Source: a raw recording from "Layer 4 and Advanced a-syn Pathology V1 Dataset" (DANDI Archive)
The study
Alpha-synuclein preformed fibrils, which seed Lewy-like aggregates, were injected into mouse primary visual cortex (V1), and neuronal calcium was imaged there in vivo. Scnn1a-Cre:GCaMP8s mice were used for layer 4 and Thy1-jRGECO1a mice for advanced pathology.

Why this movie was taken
It is one of many runs collected to follow V1 activity at a late stage, here 12 months after injection, in live Thy1-jRGECO1a mouse 1258. Whether this mouse received fibrils or was a control is not stated. The run is labelled DG, read as drifting gratings; stimulus times are not stored. Two-photon imaging of jRGECO1a, a red calcium indicator in excitatory neurons that brightens when they fire; it does not label aggregates. Left: fluorescence, fixed contrast. Right: dF/F in the same field against each pixel's 30th percentile in this clip, 0% black to +44% white; fine speckle is noise, embossed edges are tissue motion. Raw rate 10 Hz, 4 frames averaged, so 0.4 s per movie frame; 59.6 s excerpt (raw frames 177-776 of 1500). Frames were rigidly aligned (up to 2 px) and smoothed in time and space, so brief events are blurred; bleaching was not corrected. Scale not recorded; the view may be rotated or mirrored.

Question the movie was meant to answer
Which cells or regions in this field change in calcium signal during the run, when, and how strongly?

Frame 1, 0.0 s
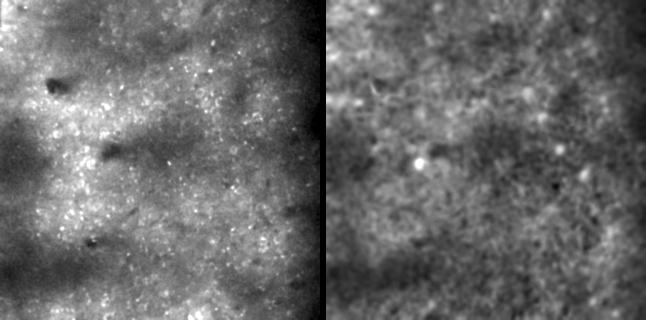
These are excitatory neurons of mouse visual cortex, packed among their own dendrites and axons (the neuropil) and crossed by blood vessels. Many somata appear as small rings because the indicator carries a nuclear export signal, while vessels carry no indicator and probably account for the dark pits and broad shadows. The compact bright specks could be small processes or indicator trapped in lysosomes, as reported for these Thy1-jRGECO1a mice [PMC6181368], so steady brightness alone does not mean firing. When a neuron spikes, calcium enters through voltage-gated channels, binds jRGECO1a and brightens it; pumps then clear the calcium over hundreds of milliseconds. Drifting gratings normally drive orientation-tuned subsets of cells, so the run probes how sparse and how strong responses are at 12 months, when fibril-seeded pathology, if this mouse has it, could have altered excitability.

Right now few somata are active, but the neuropil is broadly raised, typically about 16% above its clip baseline. Noise alone would not lift the whole field, so this is probably shared calcium, with some not-yet-bleached indicator possible. One ring-shaped neuron beside a vessel is strongly active, at or above the +44% ceiling, and a few soma-sized spots on the other side of the field are more weakly raised. The clip opens with this neuron already bright, so its onset is unseen.

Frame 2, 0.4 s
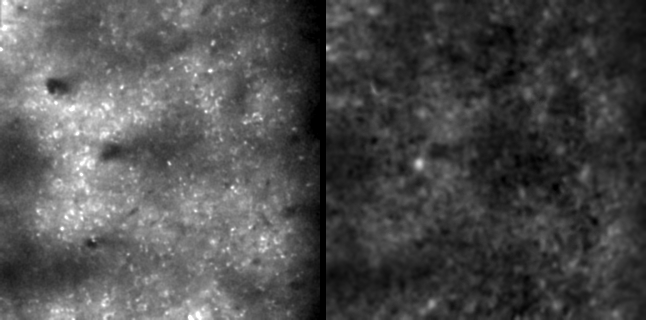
Calcium is falling across the field, as expected when a burst of firing ends and pumps clear the calcium. The strongly active neuron beside the vessel has dropped to about +35-37% but is still the brightest cell, so its firing has probably slowed or stopped and jRGECO1a is releasing its calcium. Because its peak was clipped, the size of the fall cannot be read. The weaker soma-sized spots on the far side have largely sunk into the background, and no new cell has clearly switched on.

The surrounding neuropil dims at the same time, its dF/F roughly halving over a wide area. That is too fast for bleaching, which I had offered as one source of the grey. The fixed bright specks stand out from their surroundings almost as much as before, losing about 3% of their contrast while the surrounding tissue loses 9%. Dimmer light would have cut both equally, so a shared wave of synaptic and dendritic activity ending is the better reading, perhaps after a grating or a change in arousal; a small tissue shift may add to it.

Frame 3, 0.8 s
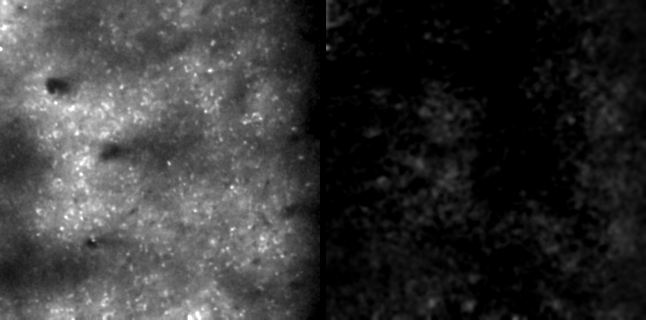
The neuron beside the vessel has nearly finished its calcium transient. From at or above the ceiling at the start, it has sunk to a faint spot about 12% above baseline, against some 3% around it. It fell further in this interval than its neighbours did, so part of the loss belongs to the cell itself: firing has probably stopped, with calcium being pumped out and released from jRGECO1a within about a second. No new neuron has clearly switched on.

The neuropil has also kept falling, now to or below its baseline across much of the field. Weak signal remains in a patch near that neuron and along the far side. The drop is smooth, spans hundreds of cells and takes in silent areas, as expected if many axons and dendrites quiet together; neuropil fluctuations in V1 are known to be coherent over at least 200 micrometres [PMC5519560]. The specks have lost roughly half as much contrast as the tissue has lost light since the start, so slight movement or dimming may account for part of it, but not all. Because baseline is the 30th percentile, dipping below it does not by itself mean inhibition.

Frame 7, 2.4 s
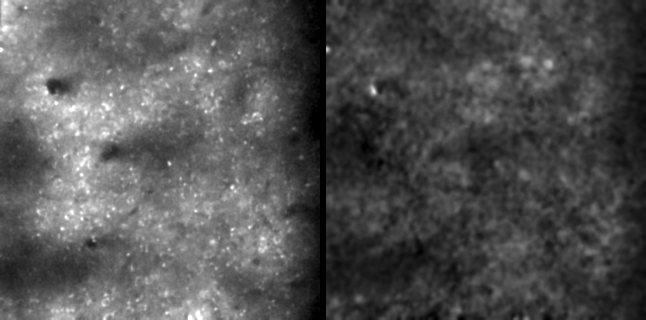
Calcium is rising again, and a small group of neurons is now joining in. The neuropil reached its low point near 1.2 s, then climbed over about a second to roughly 10% above baseline across most of the field. Two or three soma-sized spots close together, and weaker ones nearby, emerged by 2.0 s and stand well above that rise at 2.4 s. Such local growth suggests spiking, with calcium entering faster than pumps remove it. A grating may have recruited them, but stimulus times are unknown.

One cell on the far side was already brightening while the neuropil was lowest, then faded relative to its neighbours, so its signal does not simply follow the shared one.

The recovery also fits network activity better than a passing focal shift, because the fixed specks regain only about half as much contrast as the tissue around them gains light. The bright rim at a vessel, paired with a dark edge, is probably tissue or vessel-wall movement rather than firing.

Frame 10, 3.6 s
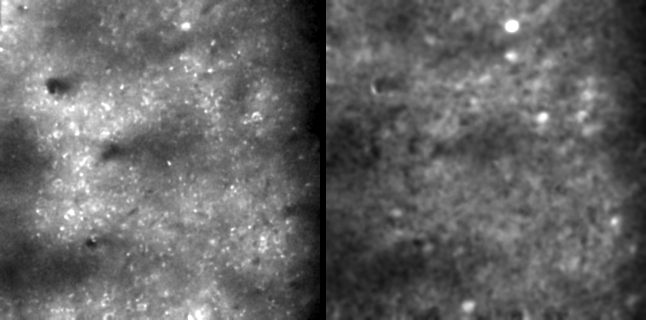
A sparse set of neurons is now firing strongly, one after another, while activity in the surrounding neuropil builds. A neuron far from the earlier vessel-side cell switched on abruptly between 2.4 and 2.8 s, was practically at the +44% ceiling by 2.8 s and stays there; its soma, barely visible before, now stands out in raw fluorescence, nearly 80% above its own baseline, so this is a large calcium load, probably from a spike burst. A second neuron rose alongside it, peaked near the ceiling at 3.2 s and is already slightly dimmer, so its firing has probably slowed. Others joined later, including one next to the first neuron and one at the field's edge, both still brightening.

The group that emerged by 2.4 s has mostly blended into the neuropil, which now sits roughly 15% above baseline. Staggered onsets and different decays favour real network activity over a focal shift, at least for the somata. A grating could recruit such a subset, but spontaneous or arousal-linked activity could too.

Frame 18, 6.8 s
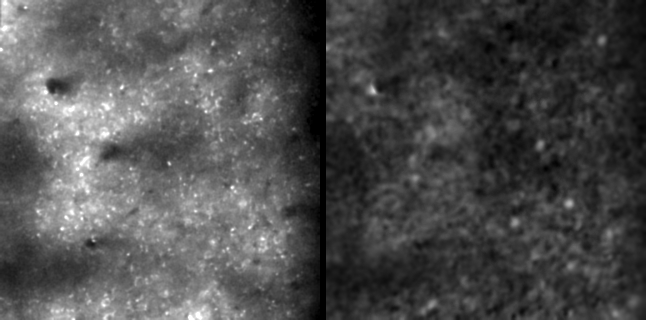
Activity passed through a succession of small neuron groups, then calcium fell across the whole field. The strong neuron from 3.6 s was still at the ceiling at 4.0 s and fell sharply by 4.4 s, while its partner had already sunk into the neuropil. Different cells peaked around 4.8-5.2 s, including one beside the edge neuron, then others near 5.6-6.0 s. A last group, with one neuron at the ceiling and another close to it, held until 6.4 s. Most stood out for only about a second, so each probably fired a short burst before pumps cleared its calcium. This turnover could reflect different tuning to a drifting or changing grating, or spontaneous activity.

The neuropil faded unevenly from about 5 s, lasting longest around the central vessels, which suggests regional differences in input. Between 6.4 and 6.8 s its dF/F dropped by more than a third almost everywhere, and the last group dimmed with it. This resembles the opening fall, about six seconds earlier, so a stimulus cycle is possible. A vessel rim brightened at the same moment, so some tissue moved, but the fixed specks kept their contrast, so the drop is mainly a loss of neuropil signal.

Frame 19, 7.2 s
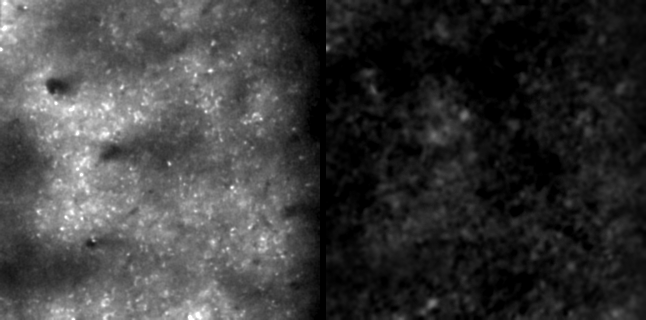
The network is now nearly quiet. Neuropil calcium has kept falling, to or below baseline over much of the field, and the last group of neurons from 6.4-6.8 s has sunk into the background, so those cells have probably stopped firing and are clearing their calcium.

The quieting is uneven. A weak patch persists around the central vessels, where neuropil activity also lasted longest before. At its edge, one soma-sized spot holds its signal while its surroundings fall, and a spot near the field's margin also remains. These could be cells still firing weakly or clearing calcium slowly, which a uniform loss of light would not explain.

The bright vessel rim has faded too, while the neuropil continued to drop. This weakens my suggestion that the movement marked by that rim drove the fall, although a focal shift remains possible. The repeat of the opening decline still fits a stimulus cycle, but two falls cannot establish one.

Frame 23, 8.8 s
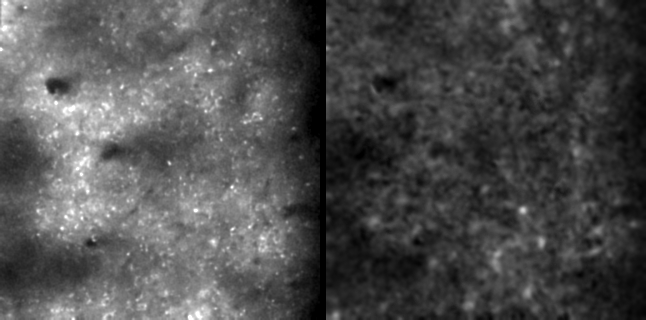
Activity is returning, with scattered neurons switching on as calcium rises again in the surrounding neuropil. The neuropil bottomed out near 7.6 s and has climbed to roughly 10% above baseline over much of the field. The central patch that stayed active longest now blends in because its surroundings have caught up, and the soma-sized spot at its edge faded by 8.0 s.

One cell on the far side brightened at 8.0 s, before most of the neuropil recovered, and is already dim, so it probably fired briefly. Another emerged by 8.4 s and is now the brightest spot, with weaker neighbours joining. These different onsets point to cell-specific spiking on top of the shared rise.

A thin process near the central vessels brightened at 7.6-8.0 s; it could be an active dendrite or a shifted tissue edge. One vessel lumen stays dark while the neuropil brightens, which argues against added stray light. The low points, about 6.4 s apart, strengthen the case for a stimulus cycle, but slow spontaneous fluctuations remain possible.

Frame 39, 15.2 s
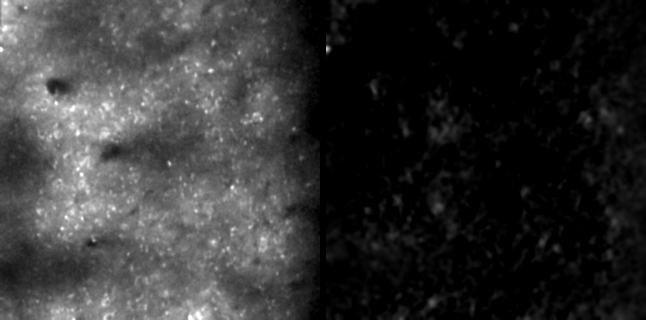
The network went through two more bouts of activity and has now fallen to a state as quiet as the 1.2 s low. Neuropil calcium rose by 10.0 s, dropped by 10.8-11.2 s, recovered by 12.0 s, then declined unevenly until nearly the whole field sat at or below baseline.

Several somata, spread across the field, reached the ceiling in turn: one near the edge at 9.2-9.6 s, another at 10.0 s, one beside a vessel at 12.8 s. The 10.0 s neuron was the most persistent. It faded only partly by 10.8 s, rose weakly again to about 27% at 11.6 s and was clipped once more at 13.2-13.6 s, so it probably fired at least two strong bursts about 3 s apart with weaker firing between. Most other cells joined only one bout. A neuron next to the central vessel shadow stayed raised from 12.0 to 14.0 s, dipping at 12.8 s and peaking at 13.6 s, which suggests repeated firing.

Somata still active at 14.0 s have now almost vanished, while weak signal lingers around the central vessels. Edges embossed at 14.0 s indicate tissue movement, but fixed specks lose only about 4% of their contrast while the surrounding tissue loses about 14%, so movement is not the main cause of the drop. The extra dip at 10.8 s and the later trough do not fit the 6.4 s cycle I favoured, so irregular spontaneous or arousal-linked fluctuations gain weight.

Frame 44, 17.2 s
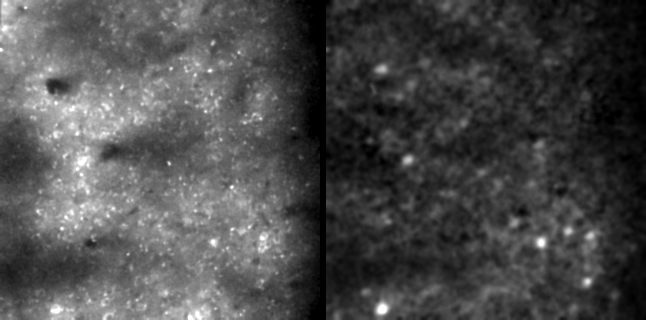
The network stayed silent for about a second, then a sparse set of neurons fired almost together. Neuropil calcium kept falling after 15.2 s, so that was not the floor: nearly the whole field sat below baseline from 15.6 to 16.4 s. One neuron near the field's edge, the same one that was bright at 4.0 s, brightened within this silence and was fading by 16.4 s, so its brief burst was independent of the shared signal.

By 16.8 s, several separated somata and the neuropil rose together. At 17.2 s two distant neurons are near or at the ceiling and visible in raw fluorescence, suggesting spike bursts, while the neuropil is only about 7% above baseline. One of the two was just detectable at 16.4 s, before the shared rise. A near neighbour of that cell is now starting to brighten beside a small dark patch. A common input, from a grating or an arousal change, could recruit such a set; these onsets are tighter than the earlier staggered ones.

Vessels and specks keep their positions through the trough, and from 13.2 to 16.0 s the specks kept their contrast while the surrounding tissue dimmed by a fifth. Dimmer light would have reduced both, so most of this silence is probably real.

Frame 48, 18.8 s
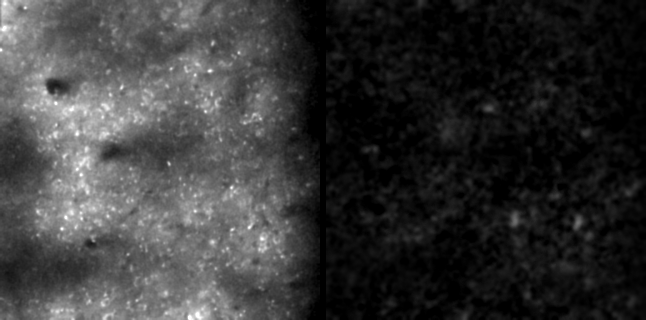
Firing passed to other neurons, then the whole field quieted within about a second. As the neuron bright at 17.2 s on the far side faded, its close neighbour, which had begun to brighten at 17.2 s, reached the ceiling by 17.6 s and held it at 18.0 s. Its soma also brightens in raw fluorescence, so it probably fired a spike burst.

A neuron at the opposite edge peaked near the ceiling at 18.0 s, while the other earlier leader was already fading. These offsets suggest staggered recruitment within a shared bout.

Neuropil calcium held at about 7-8% until 17.6-18.0 s, then fell to about 2% above baseline by 18.8 s, a shallower trough than the last. Another spot became prominent at 18.4 s, but it and the fading neighbour are stretched in a similar direction, so movement may contribute. This bout lasted only about two seconds, further weakening a fixed 6.4 s cycle.

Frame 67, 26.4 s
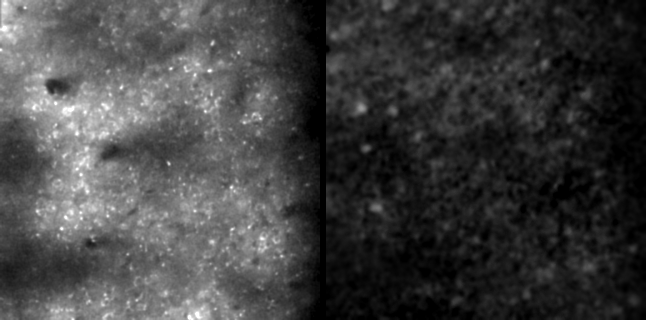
The network ran through a relay of brief firing, then fell into its most complete silence so far, from which it is only now emerging. At 20.0 s one neuron, briefly active at 13.6 s, was at the ceiling, its cytoplasmic ring bright in raw fluorescence at about 80% above its own baseline, so it probably fired a strong spike burst. It stayed clipped until 20.8 s and had cleared by 21.6 s as other somata took over. One of those stayed raised to 22.4 s, and several new, separated neurons joined by 22.0 s while the neuropil was only weakly raised.

At 24.0 s almost every cell and all the neuropil lay below baseline, and they largely remained there at 25.2 s. Between 22.0 and 24.0 s the fixed specks lost only about 3% of their contrast while the surrounding tissue lost 15%, which dimmer illumination would not do, so this is probably coordinated network silence; the black floor hides its depth. Two sites fired within it: a neuron bright at 20.0 s reached about 23% at 24.4 s, and a site on the vessel-rich side reached a similar level at 24.8 s.

By 26.4 s neuropil calcium has partly recovered, more in one half of the field, and a few somata on the vessel-rich side are moderately raised. One was also active at 20.0 s, so some cells rejoin successive bouts.

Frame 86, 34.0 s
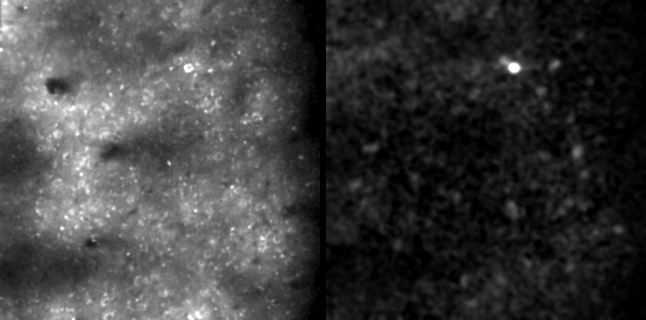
Small groups of neurons took turns firing, the network went silent for at least a second, and one neuron now leads its return. At 27.6 s a single cell near the field's edge was strongly active; it is the neuron that was clipped at 3.6 s. By 28.8 s it had given way to several separated somata, one of which held the ceiling to 29.2 s, and by 30.4 s to a mostly different set, including one on the vessel-rich side at the ceiling. Neuropil stayed only weakly raised, so these are mainly cell-specific bursts.

By 31.6 s nearly everything lay below baseline, with faint signal left in the 30.4 s ceiling cell, probably calcium still being cleared. Specks and vessels stay sharp and in place through the silence, and the specks lose only about 4% of their contrast while the tissue around them loses 17%. That argues against both a large focal shift and dimmer illumination as the main cause.

At 34.0 s a neuron weakly active at 28.8 s is at the ceiling, its ring bright in raw fluorescence, suggesting a strong burst. It is the same neuron that was clipped at 20.0 s, so strong responders can return. The deepest troughs, near 16, 24-25 and 32 s, are about 8 s apart, so a slow stimulus cycle, which I had discounted, is possible again. However, a spontaneous run from this mouse a month earlier also has two large neuropil surges about 8 s apart, so spacing alone cannot identify gratings.

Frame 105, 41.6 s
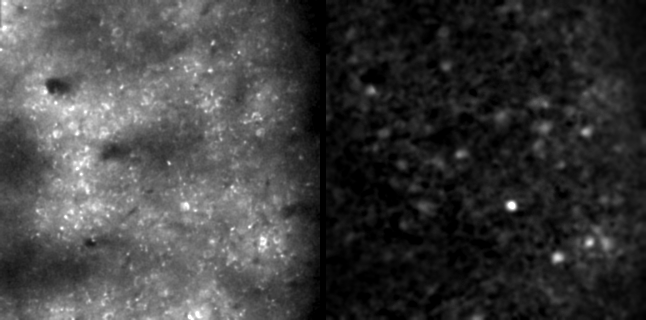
The network fell into another near-complete silence, then individual neurons fired out of it before the surrounding neuropil recovered. By 35.2 s the ceiling neuron from 34.0 s had vanished and almost every cell lay below baseline. Its burst had probably ended and its calcium was being cleared, but the shared drop may exaggerate how fast. Here the fixed specks lost about as much contrast as the tissue lost light, roughly 10% by 35.6 s, and the tissue moved slightly, so movement or dimmer light may have produced much of this trough.

At 36.4 s about half a dozen separated somata stood out while the neuropil was still below baseline, one near the ceiling and visible in raw fluorescence; that cell had also been active near 3.4 s. This is cell-specific firing rather than a shared rise. A largely different set was active at 37.6 s as the neuropil recovered, and activity was weak at 38.8-39.2 s. Two far-side neurons then rose to or near the ceiling at 40.0 s, one of them the edge cell that fired alone at 16.0 s. Now another soma is at the ceiling, probably bursting, with a small group raised nearby.

The 35.2-36.0 s trough comes only 3-4 s after the last, so the 8 s cycle I revived is not supported; irregular fluctuations fit better.

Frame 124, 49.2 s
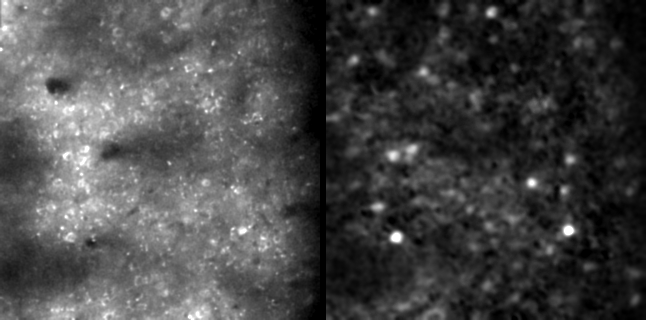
Neurons again fired out of a silent background, and their activity has now grown into a broader bout that the neuropil shares. By 42.8 s the ceiling neuron from 41.6 s and its group had vanished, and nearly all cells sat below baseline; one different soma remained faintly raised. At 44.0-44.4 s three separated cells were strongly active, two on the vessel-rich side and one far across the field, while the neuropil lay within about 2-3% of baseline. That is probably cell-specific spiking, although the spot beside the vessel could include wall movement.

The other vessel-side site was still raised at 45.6 s, had faded by 46.8 s and was bright again at 48.0 s. Its elongated signal suggests two adjacent neurons, or one firing repeatedly.

Two neighbouring somata led the recovery at 48.0 s, with a thin line toward them that may be a dendrite. Both had fired before, one at 40.0 s and the other at 42.0 s. Now two distant cells are at the ceiling and bright in raw fluorescence, probably bursting, amid neuropil activity of about 5-6%. Weak activity at 45.6-46.8 s, soon after the silence, again fits irregular fluctuations.

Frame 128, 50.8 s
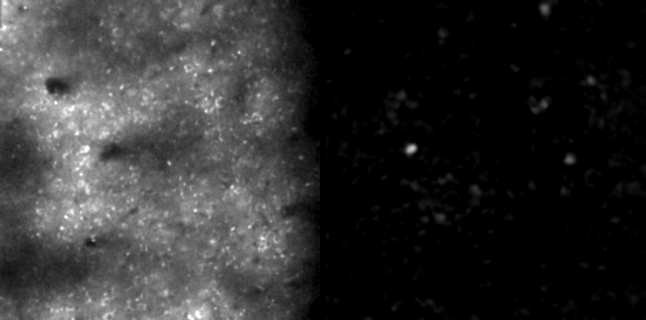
A relay of bursts ends here, and the network falls silent again within about a second. Of two neighbouring somata beside the central vessel, one faded by 49.6 s as the other reached the ceiling and brightened in raw fluorescence, so these are separate cells, and the second probably fired a spike burst through about 50.0 s. One of the two cells clipped at 49.2 s had already dropped sharply by 49.6 s while the other persisted, and a new cell joined, so firing did not stop together.

From 50.0 to 50.8 s, somata and neuropil fell together, to or below baseline almost everywhere. The vessel-side cell still carries signal, probably calcium being cleared from its large load. A far-side cell raised at 49.2 s is visible again, and another appears at the field's edge, suggesting independent firing. Vessels stay in place, and fixed specks keep their full contrast while the tissue around them dims by about 9%, so dimmer light or a focal shift cannot account for the drop. This trough follows the 42.8 s one by about 8 s, but the early 35.2 s trough still argues against a strict cycle.

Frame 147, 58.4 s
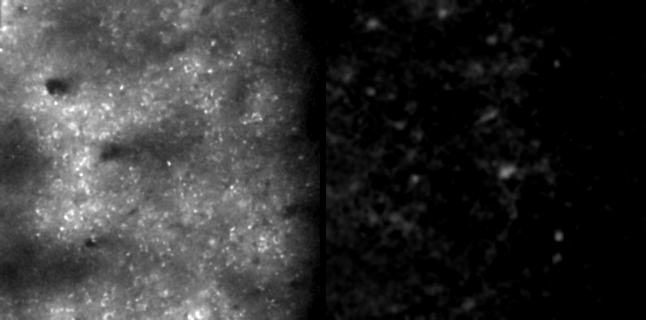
The network dropped into two near-total silences around brief, mostly non-overlapping sets of active neurons. The vessel-side cell that was clearing calcium at 50.8 s rose again at 51.2 s to about 40%, at the ceiling in its centre, while its surroundings lay below baseline, so it probably fired a second burst; by 52.0 s it too had sunk below baseline. The tissue dimmed by a fifth between 49.6 and 52.2 s while fixed specks kept their contrast, so the loss is mostly neuropil signal rather than light, bleaching or focus.

At 53.2 s several separated somata and the neuropil around them were active along one edge while the rest stayed dark, an uneven recovery. By 54.4 s those cells had faded. A neighbour of that vessel-side cell and one far from it had taken over, amid broader weak neuropil activity. At 55.2-55.6 s one soma reached about 26% almost alone. Nearly everything was dark again at 56.0-57.2 s.

At 58.4 s one soma, at about 19%, leads a weak bout, with a thin line, perhaps its dendrite. Neuropil recovers most on the vessel-rich side. The far margin also rises from the trough, by about 8%, but from a level that has sunk over the clip, so its darkness is not silence. Troughs about 5 s apart again favour irregular fluctuations.

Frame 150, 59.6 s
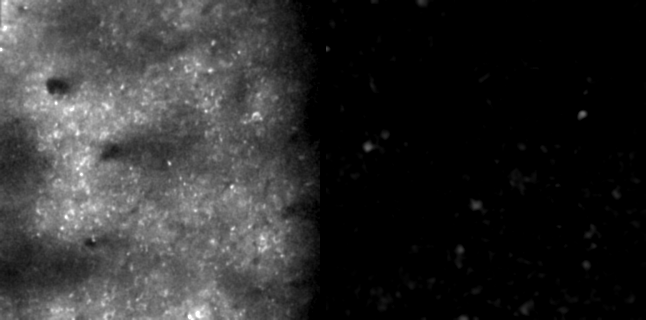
The last bout collapsed almost at once, and a few neurons fired while the rest of the network was silent. The small neuropil rise, a few percent, was lost by 58.8 s. The leading soma dimmed more slowly and was gone by 59.2 s, consistent with calcium being cleared after its firing stopped. The thin line near it vanished too, but with the neuropil, so this does not show that it was its dendrite.

A far-side neuron emerged at 58.8 s, peaked at 59.2 s at about 25%, when its soma also brightened in raw fluorescence, and is now dimming: probably one short burst. It is the neuron that led at 36.4 s. A second, more central neuron has stayed weakly raised since 58.8 s, suggesting continued firing. Two neighbouring somata beside a large vessel shadow have just risen together, perhaps through shared input.

The neuropil itself has not recovered: every region still lies about 2-4% below baseline, and the scattered new specks are no larger than noise. Dimmer light may deepen this silence, but it cannot explain such selective rises. The clip ends without resolving whether gratings drive them.

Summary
Excitatory neurons in visual cortex fired in brief, sparse, shifting groups, on top of neuropil calcium that rose and fell across the field. Spiking lets calcium in and jRGECO1a brightens; pumps then clear the calcium, so most cells stood out for only about a second.

A vessel-side neuron was active at 0.0 s and faded by 0.8 s. A relay of groups followed from 2.4 to 6.4 s, including a soma at the +44% ceiling from 2.8 to 4.0 s. Quiet periods came near 1.2, 7.6, 15.2-16.4, 24-25, 32, 35.2-36.0, 42.8, 50.8-52 and 56-57 s. Between them the leaders changed, with clipped responses including 9.2-10.0, 12.8-13.6, 17.2-18.0, 20.0-20.8, 29.2, 30.4, 34.0, 40.0, 41.6, 44.4 and 49.2-50.0 s. Several leaders came back: one neuron led at both 20.0 and 34.0 s, and the 3.6 s neuron fired again at 27.6 s. At 59.6 s a few somata were raised in an otherwise dark field.

The irregular intervals do not establish a stimulus cycle. In most of the deep troughs fixed bright specks kept nearly all their contrast while the tissue around them dimmed by 12-21%, so most are loss of neuropil signal, not dimmer light; the 35 s trough is the exception. Over the clip the surrounding tissue dimmed by about 14% but the specks by only about 4%, so falling neuropil calcium probably explains much of the slow decline, though bleaching of free indicator cannot be excluded.

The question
The movie answers this partly. It shows clearly that scattered single neurons change most, reaching at least +44%, and roughly when: two distant cells at 17.2 s, one at 3.6 s and another at 41.6 s, all also visible in raw fluorescence, where the strongest rose about 80%. Neuropil changes less, typically up to about 16% above baseline in the first 15 s and about 8% later, and spans most of the field.

True peaks in the dF/F view are clipped, brief events are blurred, and the falling baseline makes early and late amplitudes hard to compare. The far margin declined most, so its late darkness is unreliable. Without stimulus times, treatment or a control, the clip cannot show grating tuning or any effect of pathology. A second grating run from this mouse dips at roughly 9-12 s intervals, and a spontaneous run has neuropil surges too, so the timing here does not reveal the gratings.

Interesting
1. Some somata fired while neuropil was below baseline (16.0, 36.4, 51.2, 55.2 and 59.2 s). They may have private inputs or higher excitability. I am confident of the somatic rises and fairly confident that most of the surrounding dips were neuropil quieting. Test with neuropil-corrected traces, an inert reference fluorophore and targeted electrophysiology.

2. Neighbouring neurons took turns (17.2-18.0 and 49.2-50.0 s). Sequential tuning, local connections or chance could explain this. Confidence is moderate for the handovers and low for a mechanism. Test by aligning cells to grating direction, comparing pairwise lags with shuffled data, and stimulating single cells optically.

3. The same neurons returned in separate bouts: one at 13.6, 20.0 and 34.0 s, one near 3.4, at 36.4 and at 59.2 s, and one at 28.0, 40.0 and 48.0 s. Repeated presentation of a preferred grating, or a small set of unusually excitable cells, could explain this. Confidence is high that they are the same cells and low for the cause. Test by repeating gratings with logged times, and by asking whether the same cells lead in spontaneous runs.

